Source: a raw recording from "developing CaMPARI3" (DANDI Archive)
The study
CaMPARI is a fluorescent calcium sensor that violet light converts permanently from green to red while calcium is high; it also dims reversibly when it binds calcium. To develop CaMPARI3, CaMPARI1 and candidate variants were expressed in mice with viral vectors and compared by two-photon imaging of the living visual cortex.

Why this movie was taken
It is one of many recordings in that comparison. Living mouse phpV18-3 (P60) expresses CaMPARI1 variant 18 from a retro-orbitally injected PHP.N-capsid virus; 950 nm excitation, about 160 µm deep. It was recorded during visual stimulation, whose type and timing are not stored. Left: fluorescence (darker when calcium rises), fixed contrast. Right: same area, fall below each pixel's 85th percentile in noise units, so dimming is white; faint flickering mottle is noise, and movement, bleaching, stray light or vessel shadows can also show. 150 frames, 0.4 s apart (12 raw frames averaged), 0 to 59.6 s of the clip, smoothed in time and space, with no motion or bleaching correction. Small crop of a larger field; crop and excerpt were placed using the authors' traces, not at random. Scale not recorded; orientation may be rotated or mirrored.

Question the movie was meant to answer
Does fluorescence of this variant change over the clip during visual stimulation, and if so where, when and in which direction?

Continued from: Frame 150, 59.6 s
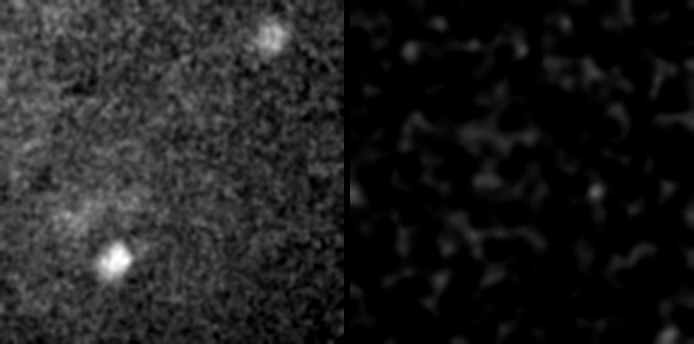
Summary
Two neurons carry CaMPARI1 variant 18 within weakly labelled neuropil. When a neuron spikes, calcium enters through voltage-gated channels and binds the sensor, which dims until the calcium is cleared. Activity should therefore dim most of a soma and then reverse.

Neither neuron did this convincingly in 59.6 s. Their raw brightness stayed within about 4% of its bright level, a range that noise on cells this bright can produce, with little sign of bleaching. The brighter soma had one brief soma-wide fall, about 4% at 23.2-24.0 s, and a weaker, longer one at 32.0-35.6 s. Its upper edge dimmed repeatedly, most strongly at 47.2-48.0 s, and the dimmer soma's upper edge dimmed then too while its lower edge brightened. Both cells drift slowly in the same direction through the clip, so movement explains most of the edge signals. The whole field dimmed twice: by about 1% from 14.0 to about 18.4 s, and again at 38.4-42.0 s, when the haze beside the brighter cell also dimmed briefly. Movement, light loss and diffuse neuropil calcium all remain possible causes.

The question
The movie answers the question only partly. Fluorescence fluctuates locally and across the field, but I see no convincing calcium-dependent change in either soma and no sustained brightening or dimming. The best calcium-like candidate is the brighter soma at 23.6 s, because upper and lower sides fall together and neither the other cell nor the neuropil follows; its size still borders on noise. The strongest spot, near 47.6 s, is best read as movement. The most widespread dimming is at 38.4-42.0 s. None can be linked to stimulation without its timing. A transient that dimmed a whole soma by 5-6% or more should have stood out, so larger responses were absent from these two cells. The variant itself is not insensitive: in another recording from this mouse, about 100 µm deep, one soma dims by about a quarter of its raw brightness, fills the dimming map and recovers over several seconds. Here the cells may have been silent, weakly driven or steadily active, or their dimming too small to detect.

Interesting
1. The brighter soma looks filled, with no clear dark nucleus. CaMPARI constructs can carry a nuclear export signal (PMC8773224 describes one for CaMPARI2), though this one's is not stated. In cultured neurons, long or strong GCaMP expression fills the nucleus and goes with cell damage (PMC5904127), so filling could matter here; an optical section missing the nucleus would look the same. Confidence is low, because part of the soma also reaches the top of the display range. A z-stack and a nuclear stain would test it.

2. Both somata dim along the same margin, repeatedly, while their opposite sides hold or brighten. I favour small shared movements, with good confidence for 47-49 s, over calcium confined to one part of each cell. Motion registration and a calcium-insensitive co-label would separate these: movement should change both signals, calcium only the sensor.

3. The neuropil dims for several seconds around 14-18 s and 38-42 s without a convincing somatic response. Arousal-related or subthreshold input could do this, but so could a focal shift or light loss; in awake mouse visual cortex, axial movement during running mimics activity in small structures (PMC7318612). Confidence in a neural cause is low. Recording pupil size, running and stimulus times alongside a co-label would show whether the dips follow behavioural state or visual input.

